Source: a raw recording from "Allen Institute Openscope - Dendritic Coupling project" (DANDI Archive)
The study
Awake head-fixed mice, free to run on a wheel, watched Gabor-patch sequences and natural movies, whose learned patterns were violated in later sessions. A mesoscope recorded two depths of a visual cortical area at once, to ask whether coupling between apical dendrites and cell bodies depends on how well visual input matches predictions.

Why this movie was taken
It is one recording of many, not chosen for what it shows, with regular sequences and no violations. Male mouse 690226 (Cux2-CreERT2;Camk2a-tTA;Ai93, 142 days old), posteromedial visual area; GCaMP6f in layer 2/3 pyramidal neurons brightens as calcium rises. Left: nominal depth 50 µm, aimed at apical dendrites (may include upper somata). Right: 169 µm, aimed at cell bodies. Bright cells can ghost at the same spot in the other panel. Blank screen 0 to 9.9 s, then Gabor sequences to 50.1 s (four 0.3 s images, 0.3 s blank, every 1.5 s). Running speed is listed as 0 cm/s throughout. Recorded at 9.5 Hz, 3 raw frames averaged per frame (about 0.3 s), so brief events are blurred. Motion-corrected and denoised by the authors; fixed contrast set separately per panel. Scale not recorded; orientation may be rotated or mirrored.

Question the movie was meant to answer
Which structures at each depth change brightness, when, and does any change relate to the stimulus or to activity in the other plane?

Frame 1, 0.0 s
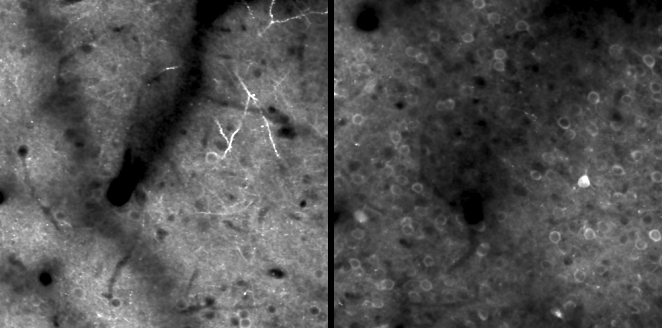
Layer 2/3 pyramidal neurons of this visual area sum inputs near the soma with inputs arriving on apical tufts near the pia. In other work, feedforward signals reach mainly the former and feedback, possibly carrying predictions, contributes strongly to the latter. Spikes open voltage-gated calcium channels, and dendrites also gain calcium through NMDA receptors, back-propagating spikes or local dendritic spikes; GCaMP6f reports all of these without separating them. Comparing the depths asks whether tuft and somatic activity rise together, here during regular sequences.

The screen is blank, so any activity now is spontaneous. Most cells at the deeper plane look quiet: their somata are dim rings, because the indicator fills the cytoplasm but is largely excluded from the nucleus. One soma is bright throughout, which could mean high calcium or a cell overfilled with indicator; only its later time course can tell. In the shallow plane, one branching dendritic arbor, studded with probable spines, stands out from dim neuropil, with other lit segments nearby. Its branches probably share one parent, whose soma is not identifiable here. A few ringed somata show that this plane also catches upper layer 2/3. Unlabelled blood vessels appear dark, and the large superficial one probably shades the deeper tissue beneath it.

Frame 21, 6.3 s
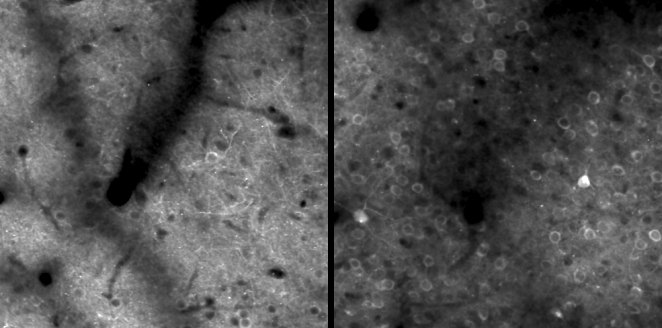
With the screen still blank, layer 2/3 dendrites fire spontaneous calcium events that engage whole branch systems. The shallow arbor fades by 0.9 s, then relights more strongly at 2.2 to 2.5 s and is mostly dim a second later, a time course that fits clearance plus GCaMP6f's own decay. Its separated branches, and the segments farther up and across the vessel, light together both times, supporting a common parent, although synchronous neighbours could look the same. A second arbor below it lights at 1.9 s, one frame earlier, so it probably belongs to another cell. Such broad events could come from back-propagating spikes or a widespread dendritic spike.

At 3.8 s, separated shallow branches below the ringed soma and near the lateral edge brighten together, and several deep neurites and a blurred soma-sized glow rise with them. One neuron sampled at both depths is the likeliest reading, though co-driven neighbours could look alike.

The nearby shallow soma does not flash with the arbor, so it is probably not its parent. Deeper, single somata flare at 2.8 and 5.4 s, and another fills along with its neurites at 5.7 s, none with a new arbor event. A filled soma starts to brighten at 6.3 s. The constantly bright soma shows no transient, favouring overfilling, though display saturation could hide one.

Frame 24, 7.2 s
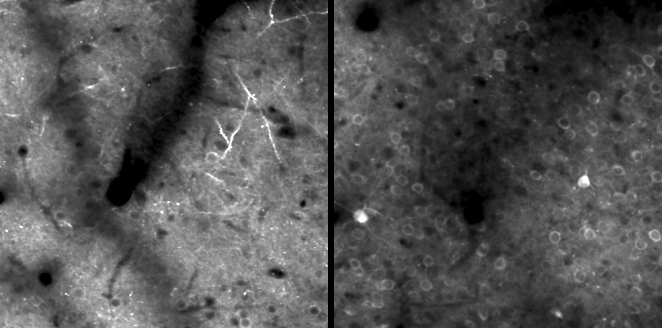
The shallow arbor fires a third spontaneous calcium event, still on the blank screen. All of its separated branches, including the part farther up near the field's edge, rise together at 6.6 s, peak about 6.9 s and are fading by 7.2 s. This repeated recruitment strengthens the case for one parent, and again fits back-propagating spikes or a widespread dendritic spike; 0.3 s frames cannot show where calcium entered first.

As it fades, other short dendrites light at 7.2 s, across the vessel and below the ringed soma. Their later onset suggests different parents or local events.

Deeper, the filled soma keeps brightening until about 6.9 s, while its processes peak at 6.6 s, probably because thin neurites clear calcium faster. Its event overlaps the arbor's, but its distant lateral position and lack of a matching burst at 2.2 s make parentage unlikely. Another deep ringed soma brightens at 6.9 s, having also been bright around 1.6 to 2.5 s; two near-coincidences make it a possible partner, not a proven parent. Coincidence or shared spontaneous drive could explain both cells.

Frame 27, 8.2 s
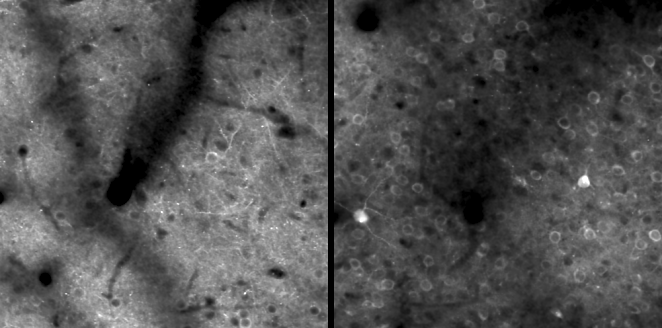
The shallow dendrites recover from their third spontaneous event while a deeper neuron fires again, so activity at the two depths separates here, still before any stimulus. All of the shallow arbor's branches dim sharply by 7.6 s and are faint by 7.9 s, as expected when calcium is cleared and GCaMP6f releases it. The short dendrites that lit later, across the vessel and below the ringed soma, are also nearly gone by 7.9 s, so their events were brief.

Deeper, the filled soma and its processes ease down to 7.9 s, then rise together at 8.2 s, tracing several neurites out from the cell body. This cell-wide rise probably reflects renewed spiking. The shallow arbor stays dim, which further weakens the idea that this soma is its parent. A small patch of neurites near the deep plane's centre also brightens at 7.9 to 8.2 s, with no bright shallow counterpart to suggest ghosting. The constantly bright soma remains unchanged.

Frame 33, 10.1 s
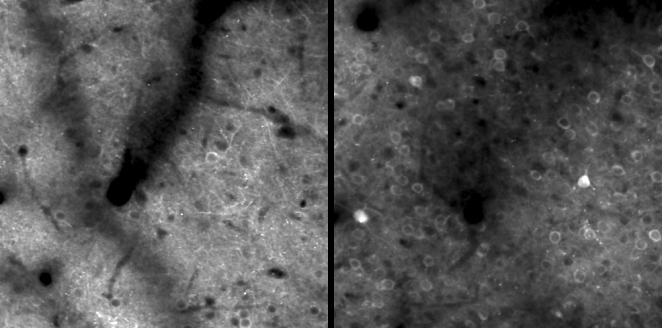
The filled deep neuron completes its spontaneous burst, and the wider network then begins to change just as the Gabor sequence starts. The filled soma and its radiating neurites brighten further at 8.5 s, consistent with added spikes spreading calcium through the whole cell. Its neurites dim markedly by 8.8 s while the soma stays bright to about 9.8 s, supporting faster clearance in thin processes. A separate beaded dendrite farther up flashes at the same 8.5 s peak; it could be this cell's own branch re-entering the plane or a neighbour's.

The shallow arbor, including its fork by the ringed soma, shows no matching event, so this burst has no evident tuft counterpart here.

At 10.1 s, a previously inconspicuous deep soma brightens abruptly, while the neuropil, the mesh of unresolved dendrites and axons, starts to rise at both depths. Gabor onset at 9.9 s makes a visual response the natural reading of the shared rise. For the single soma, one event among spontaneous ones proves little; repetition with later sequences would. Most other somata remain individually unchanged.

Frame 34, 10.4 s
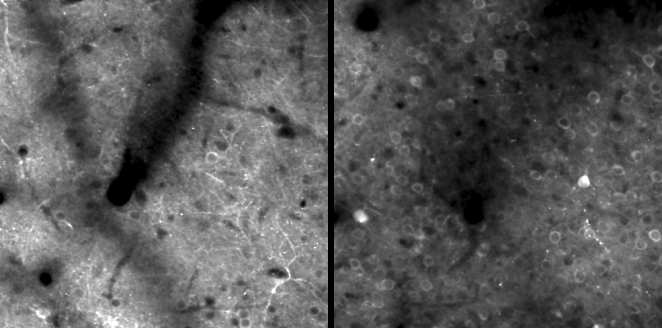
Layer 2/3 responds as a population about half a second after the Gabor sequence begins. The neuropil brightens at both depths together, by about 6% in the shallow plane and 4% in the deep one, larger than any rise on the blank screen. Many dendrites and local axons, each too fine to resolve, must therefore have gained calcium at once. In primary visual cortex, neuropil responses to gratings are more reliable than those of neighbouring somata [PMC5519560]. A visual response is the likeliest cause, although arousal at stimulus onset could add to it; later sequences must show whether it repeats.

Resolved dendrites join in. An arbor beside a small vessel lights up along its stem and several diverging branches, as back-propagating spikes or a widespread dendritic spike would produce. Separate stretches also brighten across the large vessel, and their scatter suggests several parent cells sharing input.

Deeper, most somata show no flare of their own, while a beaded process beside a ringed soma becomes clearer. The soma that flared at 10.1 s is already dimming. The missing somatic match does not prove decoupling, because parent cells may lie outside the imaged slice and weak somatic firing could be missed.

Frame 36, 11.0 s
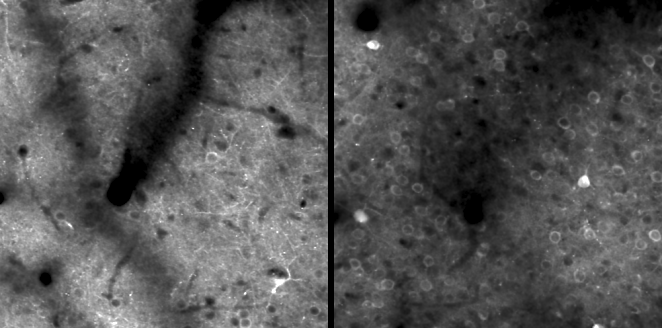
The shallow dendritic surge passes its peak and subsides while the first Gabor sequence is still running, so calcium here behaves more like a transient response to onset, or a chance burst, than a sustained signal. The arbor beside the small vessel is strongest at 10.7 s. By 11.0 s its fine branches have faded, but its thick branch point stays bright, probably because thin dendrites clear calcium faster than a larger-volume trunk. Surrounding neuropil also dims, suggesting that many weakly lit processes wane together. A short stretch beside a ringed soma across the large vessel peaks at 10.7 s too, but no wider tree is visible with it.

Deeper, the beaded process fades, and a soma near the upper vessel flares abruptly at 11.0 s, probably from a burst of spikes. Deep somata thus fire singly, one before and one after the dendritic peak, with no clear one-to-one match. Whether either follows the Gabors needs later repeats.

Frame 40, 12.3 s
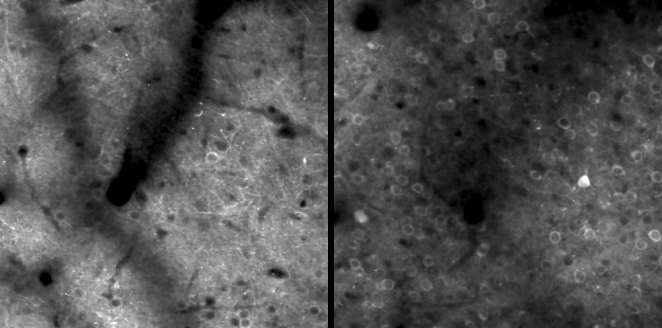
The shallow tree that lit during the first Gabor sequence recovers and does not fire again after the second begins at 11.4 s. Its branch point dims by 11.3 s and is back near baseline by 11.7 to 12.0 s, as calcium is cleared; the short stretch beside the ringed soma across the vessel fades too. The neuropil makes only a small second bump at 11.7 to 12.0 s. Adaptation, or a response mainly to the first onset, would explain this drop; so would weaker drive from these particular Gabors.

Other dendrites take over with smaller events. A lateral segment at the field's edge rises at 11.7 s and wanes by 12.3 s, while a short curved process near the vessel branch appears at 12.0 s. They follow the onset, but as different structures, so spontaneous turnover remains possible.

Deeper, the soma near the upper vessel stays bright to 11.7 s, then falls towards baseline by 12.3 s. This longer event probably reflects several spikes; its decay confirms a genuine transient, unlike the constantly bright soma, which remains unchanged.

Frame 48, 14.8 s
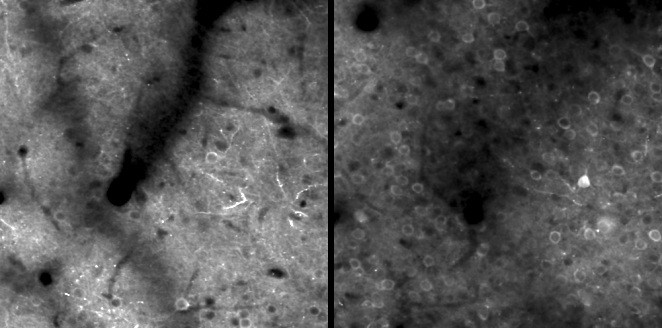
Calcium rises together at the two depths, repeating the joint event of 3.8 s and strengthening the case for one neuron sampled in both. Shallow branches below the ringed soma and near the lateral edge light together at 12.9 s, fade by 13.6 to 13.9 s and return more strongly at 14.5 s. The deep neurites and the blurred soma-sized glow follow the same course, faint at 12.9 s and bright at 14.5 s. The glow lies laterally between the shallow branches. Probably an out-of-focus cell body fires while its apical and deeper dendrites fill with calcium, though neighbours sharing input could look alike. The deep neurites run differently from the shallow branches, arguing against simple ghosting.

The two peaks are 1.6 s apart and fall at or just after the sequence onsets at 12.9 and 14.4 s. A fast visual response, anticipation or chance could produce that; the 3.8 s event shows the same cell can fire without a stimulus.

The neuropil responds weakly to the 12.9 s sequence but strongly again by 14.8 s at both depths, so the population's response to the first sequence was not a one-off. A shallow ringed soma flares at 14.8 s, a beaded shallow process stays active, and the lateral filled deep soma dims.

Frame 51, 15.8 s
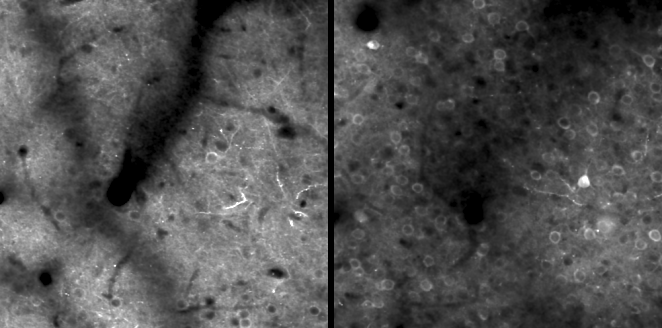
The candidate neuron sampled at both depths fires again. Its shallow branches below the ringed soma and near the lateral edge fade together by 15.4 s, then rebound at 15.8 s, as the deep neurites and the blurred soma-sized glow also dim and recover. Another shared cycle fits one cell whose soma and dendrites load with calcium together, though co-driven neighbours remain possible. This frame averages across the 15.9 s sequence onset, and the event has not visibly peaked, so its timing cannot yet separate a fast onset response from anticipation, a response to earlier images or intrinsic bursting.

The population response to the 14.4 s sequence meanwhile decays, with neuropil back near its earlier level by 15.4 to 15.8 s, as a transient rather than a sustained signal would.

Other cells act separately. A curved shallow process beside a small vessel lights at 15.1 s and nearly fades by 15.8 s; the shallow ringed soma and beaded process also quieten. Near the upper vessel, a deep soma flares at 15.4 s and stays bright, probably from sustained spiking, without an obvious shallow dendrite to match. Its rise comes about 1.0 s after sequence onset, close to its 1.1 s delay at 11.0 s, which hints at a response to the fourth image.

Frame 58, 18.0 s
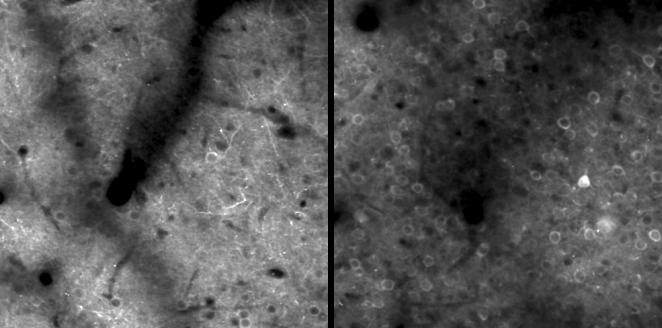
The candidate neuron sampled at both depths completes two more shared calcium cycles at close to the Gabor rhythm. Its separated shallow branches and deep neurites peak together at 16.1 s, fade by 17.0 s, then rise again at 17.3 s to a weaker peak at 17.6 s. The blurred soma-sized glow follows but is still bright at 18.0 s, after the neurites have dimmed, consistent with slower clearance from a cell body. Four peaks in a row, from 12.9 to 17.6 s, are each about 1.6 s apart, against a 1.5 s sequence period, and every rise falls around a sequence onset. A fast onset response, a late response to the preceding fourth image, or anticipation could all do this; coincidental bursting at that interval also remains possible.

The neuropil rises again at both depths by 18.0 s, after the 17.4 s onset, so the population response is recurring.

Other cells take turns. Dendrites at the far edge across the large vessel flash at 16.4 s and are gone by 17.0 s, while the deep soma near the upper vessel has already fallen back, making a shared parent unlikely. At 16.7 s the arbor by the ringed soma brightens faintly in its trunk and nearer branches, with little change in its more distant segments, so this event is weaker or less widespread than those on the blank screen.

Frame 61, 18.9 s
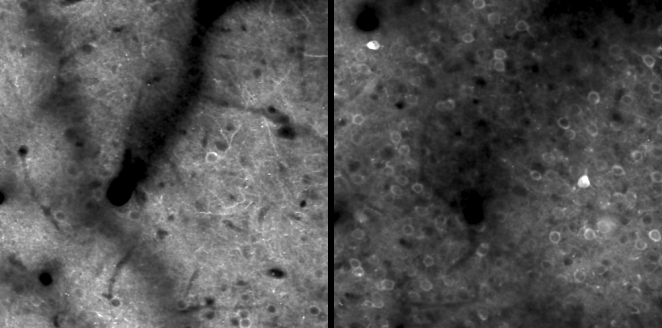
The candidate neuron sampled at both depths recovers without starting another cycle, so its apparent lock to the Gabor sequence weakens. Its shallow branches dim by 18.3 s and are near baseline by 18.9 s, with the blurred deep glow fading more slowly. The last two rises began around the blank, but none appears through the 18.6 to 18.9 s blank, so any response is unreliable or bursting was intrinsic.

The deep soma near the upper vessel, probably the one active earlier, begins to brighten at 18.3 s and climbs through 18.9 s, as accumulating spikes would produce. Its flares at 11.0, 15.4 and now 18.3 to 18.6 s all fall near a fourth image, but it skipped other sequences, so an occasional response or coincidence both fit.

A shallow dendrite at the opposite edge lights at 18.3 to 18.6 s and is fading by 18.9 s. That distance makes shared parentage unlikely. A lower deep soma also flickers up briefly at 18.6 s.

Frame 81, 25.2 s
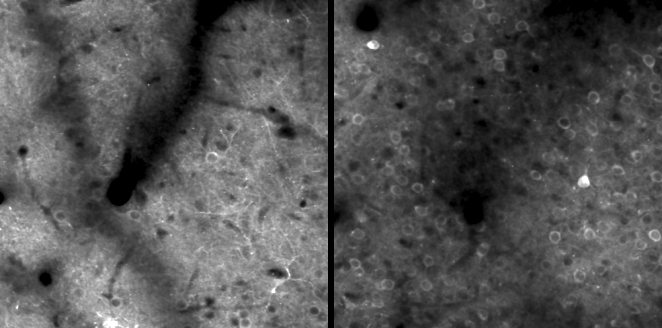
The arbor beside the ringed soma, last strongly active on the blank screen, fires again at 20.5 s, together with dendrites across the large vessel and deep neurites beneath them. The arbor's trunk, branches, top-edge segments and the short piece across the vessel all light in the frame just after the 20.4 s sequence onset, then fade by 21.1 s. A fast response to the first image could explain this, as could anticipation or spontaneous firing. The dendrites across the vessel and the deep neurites share the rise; one deep bead lies almost exactly under a shallow one and may be a ghost, but the others do not.

The candidate neuron sampled at both depths goes quiet, its glow fading by about 21 s, which weakens its apparent lock to the Gabors.

The deep soma near the upper vessel fires at 21.4 s and again from 24.6 s to a peak at 24.9 s. Both rises come 1.0 to 1.2 s after a sequence onset, like its earlier ones, and it was silent on the blank screen. This supports a response to the fourth image, though it stays dim during the sequences starting at 18.9 and 21.9 s.

Single somata flash briefly, one shallow at 19.5 to 19.9 s and others deep at 21.1, 22.7 and 24.0 s. At 25.2 s a shallow arbor beside a small vessel starts to fill with calcium, as does a distant, intense patch at the field's edge.

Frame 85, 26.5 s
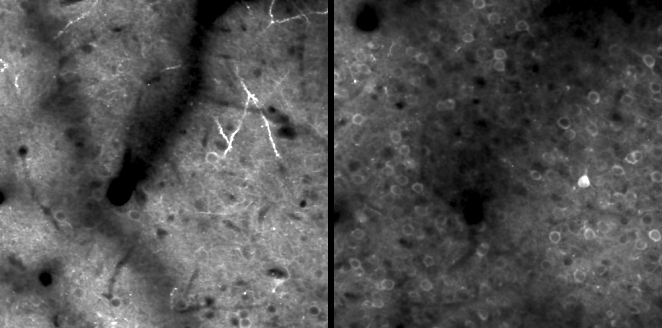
The arbor beside the ringed soma abruptly fires again. Between 26.2 and 26.5 s its trunk, spiny branches, top-edge segments and a short piece across the vessel light together, supporting a widespread dendritic spike or back-propagating spikes. The ringed soma again does not flare. A sequence began at 26.4 s, and this frame averages the 0.3 s that follow, while the frame before shows no rise. A fast response to the first image is therefore possible, and the arbor's 20.5 s event had the same timing; anticipation or intrinsic firing could also fit. One deep ringed soma, to the side of the arbor, brightens in the same frame; a single coincidence cannot make it the parent.

The arbor beside the small vessel peaks at 25.5 s, about 0.6 s after onset, then wanes. It is the tree that fired at the same delay in the first sequence, which fits an occasional visual response.

A deep soma flares at 25.8 s as the upper-vessel soma subsides. Across the large vessel, dendrites at both depths light from 26.2 s, just before the onset, repeating their joint rise of 20.5 s; one bead nearly coincides, so ghosting may contribute.

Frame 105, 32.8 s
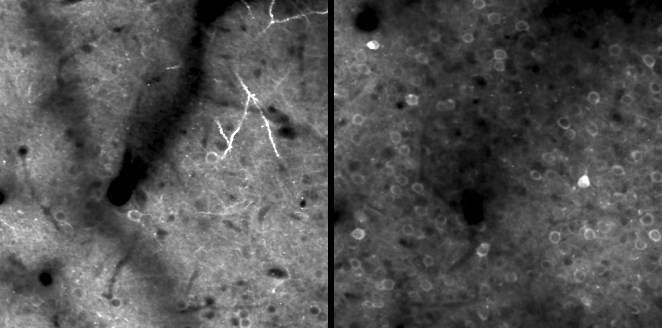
The arbor beside the ringed soma fires three more times, each at a sequence onset. It stays dim from 27.4 to 29.0 s, passing over the 27.9 s onset, then lights at 29.3 to 29.6 s, at 30.9 to 31.2 s and at 32.5 to 32.8 s, growing stronger each time and dimming between. Its separated branches and top-edge segments light together again, strengthening the case for one parent firing back-propagating spikes or a widespread dendritic spike. With 26.5 s, it has now fired at four of five successive onsets, every rise within about 0.1 s of the onset at this resolution, and it did so at 20.5 s too. A response to the first image, or learned anticipation of it, now fits better than free bursting, although the blank-screen events show it can also fire spontaneously.

At 30.9 to 31.2 s, dendrites across the large vessel and the deep neurites beneath them rise with the arbor, as at 20.5 and 26.5 s, which suggests shared drive.

Deeper, the side soma that brightened at 26.5 s does not flare with these events, weakening it as parent. Somata fire singly at 27.4 and 28.7 s. The upper-vessel soma rises at 31.8 s, about 0.9 s after onset, so it keeps its late phase. Several other somata at both depths are bright at 32.8 s. The arbor beside the lower small vessel is active separately from about 28.7 to 30 s.

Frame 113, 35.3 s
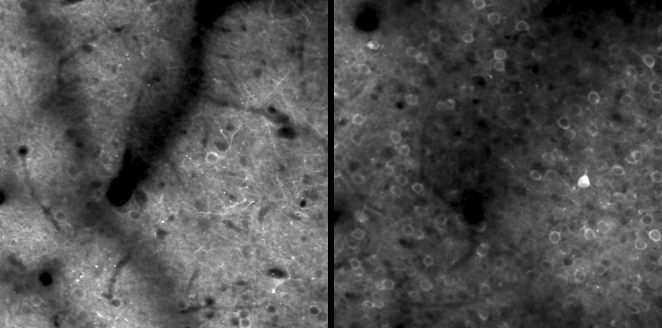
The arbor beside the ringed soma clears its calcium and then skips a sequence, so its tie to onsets is occasional rather than dependable. Its branches and top-edge segments dim together by 33.1 s, reach near baseline by 33.7 s, and stay dim after the 33.9 s onset. Weaker drive from those particular Gabors, adaptation, or a change in the cell's own excitability could each explain the gap.

The somata bright at 32.8 s do not share one time course. One deep soma beyond the large vessel peaks only at 33.1 s, the one beside the central deep vessel dims by 33.7 s, and the upper-vessel soma fades slowly to 34.4 s, probably after more spikes. Staggered firing weakens the idea of a single synchronous drive.

The candidate neuron sampled at both depths then fires again after a long silence. Its shallow branches below the ringed soma and near the lateral edge, its deep neurites and the soma-sized glow all peak at 34.7 s and fade by 35.3 s. This comes 0.8 s after sequence onset, not around onset as before, so the cell pairing is strengthened while its stimulus lock is weakened. The branching dendrite beside the lower small vessel flashes at 35.0 s. Two deep lateral somata brighten in that frame, but one coincidence cannot link the depths.

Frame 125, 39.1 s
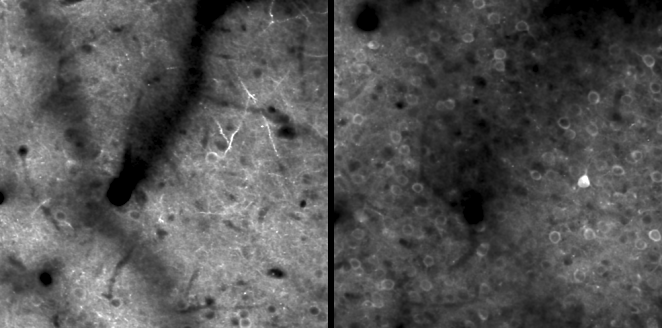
The arbor beside the ringed soma fires another tree-wide calcium event, and its timing again points to sequence onset. It stays dim after the 35.4 and 36.9 s onsets and is still at baseline in the frame ending at the 38.4 s onset. In the next frame its spiny branches, top-edge segments and the short piece across the vessel are all intense, so calcium rose within about 0.3 s of that onset. A response to the first image or anticipation fits, with intrinsic bursting still possible because the two preceding onsets failed. By 39.1 s all branches are clearing.

Deeper, the upper-vessel soma fires at 36.6 to 37.2 s and again from 38.1 s, each rise about 1.2 s after a sequence onset, as with its earlier events. A preference for the fourth image would explain this phase. It fires before the arbor on the second occasion and without it on the first, so parentage is unlikely.

The neuropil rises at both depths after the 38.4 s onset, showing that many unresolved processes share that response.

Smaller shallow events are local: an edge dendrite lights at 35.9 to 36.6 s, and one punctum, possibly a spine, flashes at 35.9 and 37.2 s.

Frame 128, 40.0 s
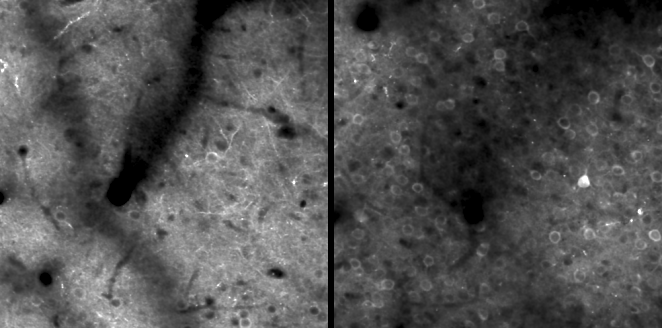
Calcium activity passes from the arbor beside the ringed soma to other dendrites at both depths. The arbor's branches and top-edge segments dim by 39.4 s and are faint by 40.0 s, with the trunk fork fading last, as expected for a larger-volume branch.

Across the large vessel, two groups of shallow dendrites, beaded stretches at the field's edge and a long spiny branch above them, appear at 39.7 s and strengthen at 40.0 s. Deep neurites in the same region rise with them, as they did at 20.5, 26.5 and 31.0 s. Repeated pairing suggests one parent sampled at both depths, or neighbours sharing input. One deep bead nearly overlies a shallow one and may be a ghost, but the other deep neurites do not. Unlike three of those earlier events, this one occurs without the arbor, so the two are separate cells. Deep neurites near the opposite edge and small shallow puncta there brighten too.

The rises straddle the 39.9 s onset: they have begun in the frame that ends just after it. A late response to earlier images, anticipation or intrinsic bursting therefore fit better than an onset response alone. Deeper, one soma beside the central vessel flickers at 39.4 s, without a clear dendritic partner.

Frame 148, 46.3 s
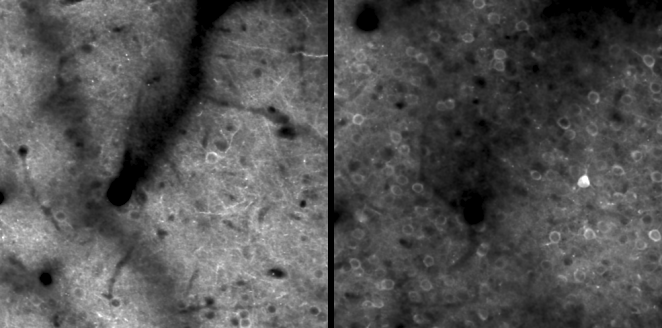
Layer 2/3 enters a phase of sparser large events: tree-wide firing stops and mostly isolated, brief events remain. The dendrites across the large vessel and the deep neurites that rose with them are all near baseline by 41.0 s. Their joint decay fits either shared drive or one parent. The arbor beside the ringed soma stays dim throughout despite four more sequence onsets, so onset firing in this cell is not obligatory.

The population response continues nevertheless. The neuropil brightens at both depths after the 41.4 and 44.4 s onsets, by about 3% in the shallow plane, while the sequences between them evoke little. Many weakly active processes can thus follow the stimulus while few resolved dendrites do.

Deeper, a lower soma flares at 41.0 s and has recovered by 42.2 s, and a lateral soma brightens at 43.2 s; neither has a clear shallow partner. Short shallow dendrites light at 42.9 s, and puncta near the lower vessel, active at 40.0 s, brighten again at 44.1 s without a visible tree, so they are probably spines, boutons or a local dendritic stretch. A thin lateral shallow dendrite lights at 41.6 to 41.9 s and again at 46.3 s, both within half a second of an onset; its other events did not all share that phase, so a visual response is only possible.

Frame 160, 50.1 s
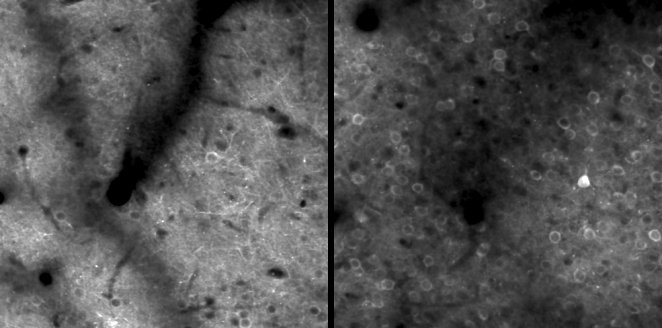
The dendrites below the ringed soma and near the lateral edge, the candidate neuron sampled at both depths, fire one more branch-wide calcium event. Their separated shallow branches are intense at 47.0 s, while neurites near the constantly bright deep soma and the soma-sized glow brighten only weakly. The weaker deep match leaves one parent or co-driven neighbours possible. By 47.6 s only weak puncta remain, and no event appears through 50.1 s despite the 47.4 and 48.9 s onsets. Calcium was high during a fourth image, not around onset as at 12.9 to 17.6 s, which favours intrinsic bursting or an occasional, loosely timed response.

The upper-vessel soma flares at 47.0 s, about 1.1 s after sequence onset, again in its usual late phase, and begins to rise once more at 50.1 s, 1.2 s after the last onset.

Other cells fire briefly and separately. The thin dendrite from 46.3 s is dim by 47.0 s. A shallow process beside the lower small vessel flashes at 47.9 to 48.2 s, and a deep lateral soma bursts at 48.8 s, then fades by 49.5 s. As the last sequence ends, a distant shallow patch brightens at 50.1 s. The neuropil rises only about 1% after the last onsets, no more than it fluctuated on the blank screen, so the population response is weak here.

